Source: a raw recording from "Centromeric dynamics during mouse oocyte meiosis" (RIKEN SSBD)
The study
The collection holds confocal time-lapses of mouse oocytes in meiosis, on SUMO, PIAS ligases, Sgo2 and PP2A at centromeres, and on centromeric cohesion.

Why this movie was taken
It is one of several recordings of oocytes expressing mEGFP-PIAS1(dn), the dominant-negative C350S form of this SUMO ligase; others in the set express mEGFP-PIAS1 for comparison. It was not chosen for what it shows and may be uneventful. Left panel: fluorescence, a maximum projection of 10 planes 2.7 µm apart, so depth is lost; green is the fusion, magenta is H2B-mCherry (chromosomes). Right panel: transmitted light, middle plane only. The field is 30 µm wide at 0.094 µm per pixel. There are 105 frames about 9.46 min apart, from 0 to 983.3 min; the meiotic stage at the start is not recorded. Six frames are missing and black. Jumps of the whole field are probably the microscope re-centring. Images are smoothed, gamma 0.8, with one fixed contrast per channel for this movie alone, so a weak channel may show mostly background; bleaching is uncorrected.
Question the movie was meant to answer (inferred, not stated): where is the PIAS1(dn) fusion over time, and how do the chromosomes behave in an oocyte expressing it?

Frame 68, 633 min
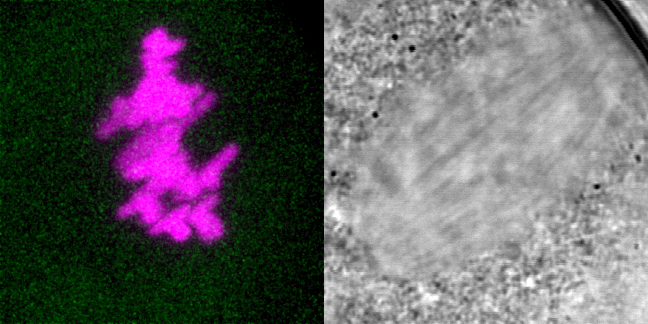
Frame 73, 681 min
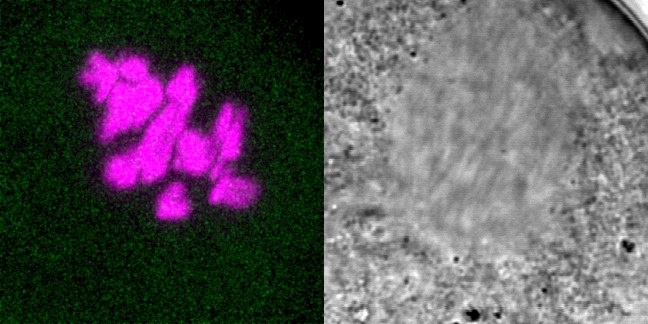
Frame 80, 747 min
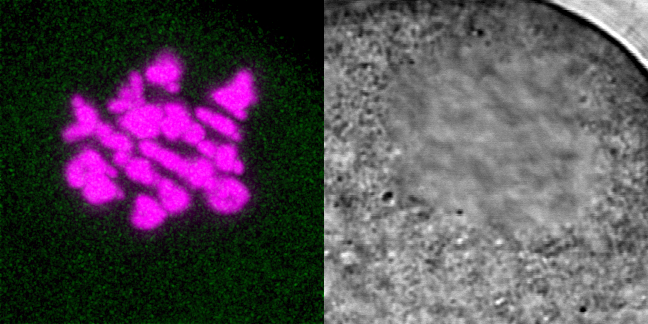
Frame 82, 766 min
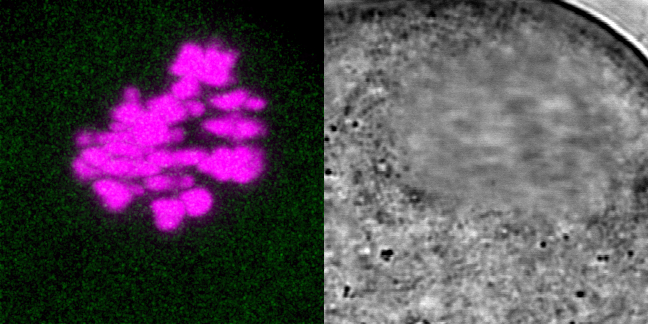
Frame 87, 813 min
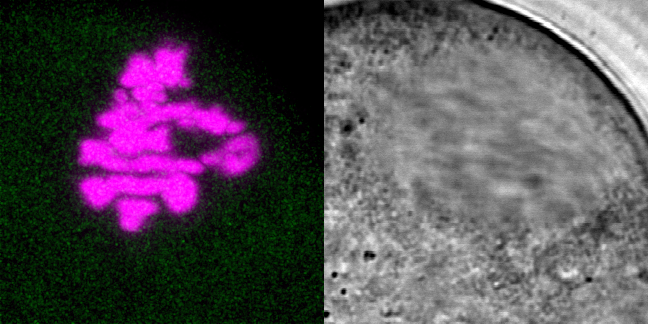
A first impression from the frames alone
One-way half-turn of the spindle axis that starts after hours of stability and then stops. Seen: rods and streaks turn little until 567 min, then keep turning in one sense from lateral, through pointing at the cortex and nearly along it, to about 180° in total by 766 min, and change by about 10° or less in the next 47 min. Random wobble would be expected to reverse. Inference: a directional torque, perhaps from cortical or cytoplasmic actin flow on a spindle without astral microtubules, or from one pole being carried around the other. The stop coincides with the set settling closer to the cortex.

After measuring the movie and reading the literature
Egg spindle turns half a circle, not flat
In one mouse egg the dividing spindle's axis, as seen in a flattened image, turns one way through about half a circle in just over three hours and then stops, but the chromosomes show that this was not a simple flat turn: the spindle probably also tipped or rolled in depth.

Tests that could not be made come first: the record holds no z-stacks, pole markers or actin inhibition, and granules lose their pattern between frames. Depth motion is therefore inferred from a projection, whole-cell rotation is not excluded for most of the turn, and cause is untested.

A mouse oocyte spindle has no centrosome-based asters to anchor it, so how it points relative to the cortex is a real question. In this oocyte, expressing dominant-negative PIAS1 and not dividing in 16 h, the spindle axis turns one way by about 180° and stops. Stretched bivalents and fibre-like streaks, measured separately, turn 179° and 182° in about 200 min and then hold. The chromosome set's long axis and, where it could be segmented, the spindle outline agree. Drift cannot produce this. The turn did not start from rest: the rods had already drifted about 30° in the same sense around f45-54. A 180° turn is seen in 1 of 6 movies.

It is probably not a flat half-turn. In f61-72 the chromosome layout turns with the axis, about 54° against 50°. In f71-80 rods turn 86°, but a ring-shaped and a triangular bivalent keep almost the same bearing; by f83 rods have turned 127° and these two about 20° in opposite directions. A planar rigid fit fails, while it recovers a simulated planar turn; a rigid 3D body fits. The projection can therefore turn a three-dimensional reorientation into an apparent flat one. The spindle outline shortens from 31-32 to 21-22 µm and the chromosome area grows, as tilt predicts.

Several measurements limit this. Two other marked bivalents moved roughly 30-40° with the turn. The set's long axis kept turning, and registration gave +57° in f72-87, mostly from one weak match. Rods look only modestly shortened. The outline was already about 25 µm before the turn. Half of the improvement in fit appears with tilt under 20°, so roll about the spindle's own axis contributes, and the tilt angle is unknown.

The stop coincides with closer settling, from about 15 µm (f70-77) to about 12 µm (f82) from the nearest cell edge. Two of five other movies show turns of about 100°, in opposite senses, one with wild-type PIAS1 and through an end-on view; three do not. Nothing ties it to PIAS1(dn) or to a fixed sense.

Rotation in meiosis II and variable orientation after pole-first migration in meiosis I are published. The source paper was not found. What remains is one well-measured example of a spindle reorienting, of modest interest.

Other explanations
1. Purely planar rigid half-turn (the reader's picture): four smooth axis measures fit it; bivalent marks and the planar fit do not. About 5%.
2. Axis turns nearly in the plane while the spindle rolls about its own axis: would keep the reader's half-turn of the axis. For: 3D fit with tilt ≤20° drops from cost 88 to 41; long rods. Against: axis error still 9.7°, cost above the noise control (26), outline shortening and larger area. About 15%.
3. Whole-oocyte rotation for all or part: granules decorrelate at 9.5 min (NCC 0.07-0.09, null 0.065-0.077), so it is untestable for f61-79. Nearest cortex stays at about 30-60° from f66 to f81 while rods turn about 135°, a weak test since a round cell could spin unseen. At f80-82 surroundings match best at 0-3° (NCC 0.10-0.11) while rods turn about 20° per frame, though the cortex edge may dominate. About 8%.
4. Remodelling, bivalents and poles shifting within the spindle: for, chromosome positions stay while rods turn; against, outline and fibres turn together. About 6%.
5. Drift, recentring or splicing: translation cannot turn an axis; only frames 62 and 78 are missing within the turn. About 1%.
Separate questions: random 3D wobble that happened to persist is not excluded with one cell, and L27 turned the other way. A PIAS1(dn) effect is not supported, since L10 with wild-type PIAS1 turns comparably.

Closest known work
Nearest: PMC6168559 (opened, passages read), mouse meiosis I. Describes pole-first migration, conflicting reports of parallel or perpendicular spindles, and both orientations at anaphase onset; its migration analysis kept only spindles staying in the horizontal plane. Same: cell type and orientation to the cortex. Different: in the passages read, no long pre-anaphase reorientation is measured. Left as new: one descriptive example, without mechanism.
PMC8448345 (opened, passages read): spindle rotation with live 3D tracking and stochastic direction. Different: meiosis II after activation, in anaphase.
PMC6959240 (opened, passages read): models the meiosis I spindle as a rigid ellipse that translates and rotates under actin polymerisation. Different: 2D; no 180° turn in passages read.
PMC4966953 (abstract only, a check, not opened): forces causing cytoplasmic streaming in mouse oocytes; a possible cause only.

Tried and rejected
- Whole-image registration without high-pass: the envelope dominates and little rotation is recovered. With high-pass it passes the +12° control at all but one step, but f77-79 (missing frame, NCC 0.27) gives an isolated +45° and f79-82 adds +21°; hand-marked bivalents were used instead for f71-87.
- Granule registration: equal to null during the turn; self-control works.
- Tilt angle from the 3D fit: follows the allowed limit.
- Rod length by autocorrelation: gives texture thickness, not length.
- Automatic angles in dividing oocytes: low coherence, unwrapping errors.

